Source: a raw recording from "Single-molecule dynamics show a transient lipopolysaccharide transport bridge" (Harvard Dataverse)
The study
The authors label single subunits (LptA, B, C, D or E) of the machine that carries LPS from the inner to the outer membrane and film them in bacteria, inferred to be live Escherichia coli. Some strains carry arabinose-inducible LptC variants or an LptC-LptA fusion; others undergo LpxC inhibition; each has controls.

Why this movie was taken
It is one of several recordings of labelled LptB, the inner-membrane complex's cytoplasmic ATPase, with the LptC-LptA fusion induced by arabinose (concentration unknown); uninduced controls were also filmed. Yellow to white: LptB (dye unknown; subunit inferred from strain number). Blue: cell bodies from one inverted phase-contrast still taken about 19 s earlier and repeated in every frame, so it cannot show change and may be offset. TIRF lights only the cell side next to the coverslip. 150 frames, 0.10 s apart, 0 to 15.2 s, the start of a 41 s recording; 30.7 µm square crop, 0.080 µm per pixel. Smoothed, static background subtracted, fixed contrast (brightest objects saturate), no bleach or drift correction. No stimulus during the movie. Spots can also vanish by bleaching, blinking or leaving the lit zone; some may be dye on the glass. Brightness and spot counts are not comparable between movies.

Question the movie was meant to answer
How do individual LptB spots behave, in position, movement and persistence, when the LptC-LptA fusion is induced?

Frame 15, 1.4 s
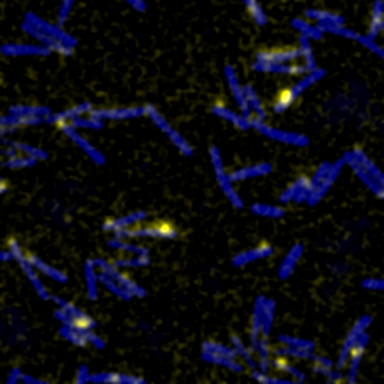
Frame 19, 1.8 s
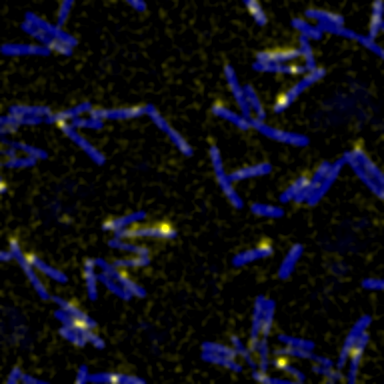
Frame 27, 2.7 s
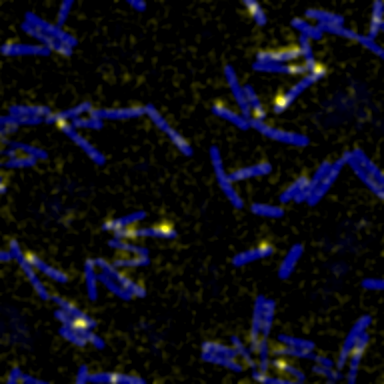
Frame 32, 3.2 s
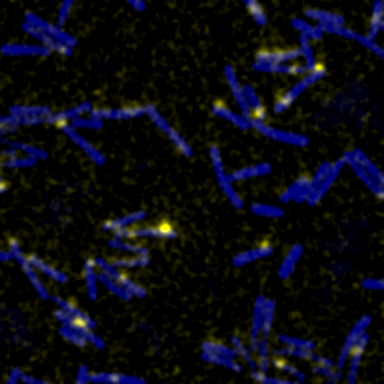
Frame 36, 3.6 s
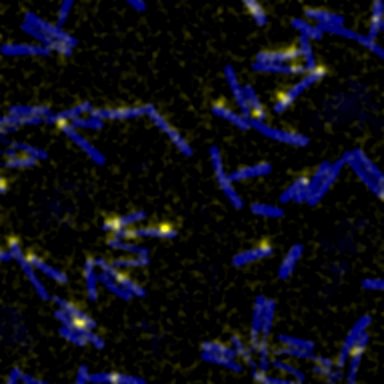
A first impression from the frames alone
One LptB signal alternates between sliding and pausing over about 1 µm of membrane. Seen: the spot slides toward one pole from about 1.0 s, moves away between 5.3 and 6.2 s, pauses, steps at 9.2 s, pauses again, and slides back from 11.3 s before it goes dark. Established: an inner-membrane complex linked to the nearly immobile outer membrane should stop, and an unlinked one should diffuse. Inference: switching within one track could report bridges forming and breaking within seconds. Brightness gaps mean that one identity is not proven.

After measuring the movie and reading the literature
LptB track mixes two molecules, then moves unevenly
In one bacterium, a glowing spot that looked like one transport protein sliding and stopping is two overlapping spots for part of its first four seconds; afterwards a mostly single spot does move unevenly, but its three pauses still creep and nothing ties them to the transport bridge.

What could not be tested comes first. Linking pauses to Lpt bridges needs a bridge-defective LptC, LpxC inhibition, sparser labels and the full recording; none was available. The one direct prediction that could be tested, that a bridged LptB should stand as still as a static spot, came out against: 3 of 3 pauses shifted 130-205 nm, against 60-89 nm for an immobile spot of equal brightness, though one is borderline after drift correction.

The path itself is real: about 1 µm back and forth along one cell, more than drift can give. But it is not one molecule throughout. In 12 of 31 frames between 14 and 44 two spots lie 0.44-0.69 µm apart, against 1 of 79 later frames and 3 of 140 frames of isolated spots. They are visible separately in frames 22-23 and 41-42. At frame 15 one is near 1.4 µm and the other near 0.9 µm, so the early slide is probably in part a change of dominant emitter. The light is not a clean one-to-two step: frames 1-13 are brighter than 45-109.

From frame 45 to 123 one spot mostly remains, and the reader is partly right about it. A single diffusion coefficient is rejected (0 of 1,000 simulations). The result stands when four large steps are removed, but within frames 70-109 it falls to p 0.08 when two are removed. I expected brightness changes to account for the speed changes; they do not (p 0.56 across the six switches). A fall in brightness at 110 accompanies fast motion, but the spot was also fast in 45-64.

In other movies 14 of 29 mobile tracks with the fusion induced and 11 of 12 uninduced also reject one diffusion coefficient, as do 23 of 114 low-spread tracks. Unevenness is thus common and not shown to depend on the fusion. Controls are few, from another date and strain label, so no opposite claim follows; native bridges could exist in uninduced cells.

Processing could contribute. The TIRF image is a flat projection of a curved surface; each frame averages 100 ms; smoothing and clipping hide close pairs; a crop of 150 of 400 frames hides the later course. None creates two resolved peaks or a 1 µm path, but projection and exposure averaging can distort apparent speed.

The source's title already states that bridges are transient; its text could not be opened. The nearest paper opened reports confined TonB and FepA motion. Seen: overlapping emitters, then uneven motion. Untested: its cause.

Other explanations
1. One LptB complex switching between bridged and free in 45-123. For: two-state model preferred; slow steps are as small as localisation noise; no brightness explanation. Against: 3 of 3 pauses creep beyond immobile controls (one borderline after drift correction); mid-track evidence rests on one or two steps. Presence in uninduced cells does not exclude it, since native bridges may exist there. About 0.2.
2. Single-D Brownian motion. For: largest 1 s displacement not excessive at one noise setting (p 0.18), though p 0.025 at the other; 56-109 and 70-109 become compatible once four, or two, large steps are dropped. Against: 45-123 rejected, 0 of 1,000. About 0.05.
3. Change of emitter or loss of one of two dyes at about 110. For: amplitude falls 40%. Against: HMM switch is at 106 with no brightness change; D already high in 45-64. About 0.3 as a contributor there only.
4. Drift, saturation or display. Drift too small; no near-identical successive frames; clipping cannot make two resolved peaks. Below 0.02.
5. One fast molecule blurred into two peaks. Against: more light in double frames, runs of successive double frames. About 0.05.

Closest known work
Nearest opened: PMC5147803, single-molecule tracking of TonB and FepA in live E. coli. Same: an inner-membrane protein and its outer-membrane partner, slow confined motion. Differs: other proteins, averaged MSD, no within-track switching in the passages read. 
Source PMC10842706: not openable; same data and transient-bridge idea by title.
PMC9997658 (ExTrack, abstract only): method for immobile/diffusive transitions.
PMC11458178 (opened): LptB2FGC conformations by ESR; cites the source only.
PMC12738788, PMC10794137, PMC9972910, PMC13742822 (opened for keywords): no Lpt tracking found.
Left as new: nothing established; only an untested possibility of within-track switching.

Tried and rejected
Rejected on checking: my first idea that the later speed changes follow brightness changes; it fails. Rejected: drift, saturation and repeated frames as the cause. Failed runs: a bootstrap with no output (rewritten in 20) and a two-spot fit that crashed (repeated in 16). Constant-noise nulls were replaced by noise calibrated on static spots. Not run: bridge-defective LptC, LpxC inhibition, sparser labels, faster frames, full 400 frames, and models other than two variances (three-state, subdiffusion). The slow runs were picked by the HMM itself, and fitted noise on static spots may include real motion.

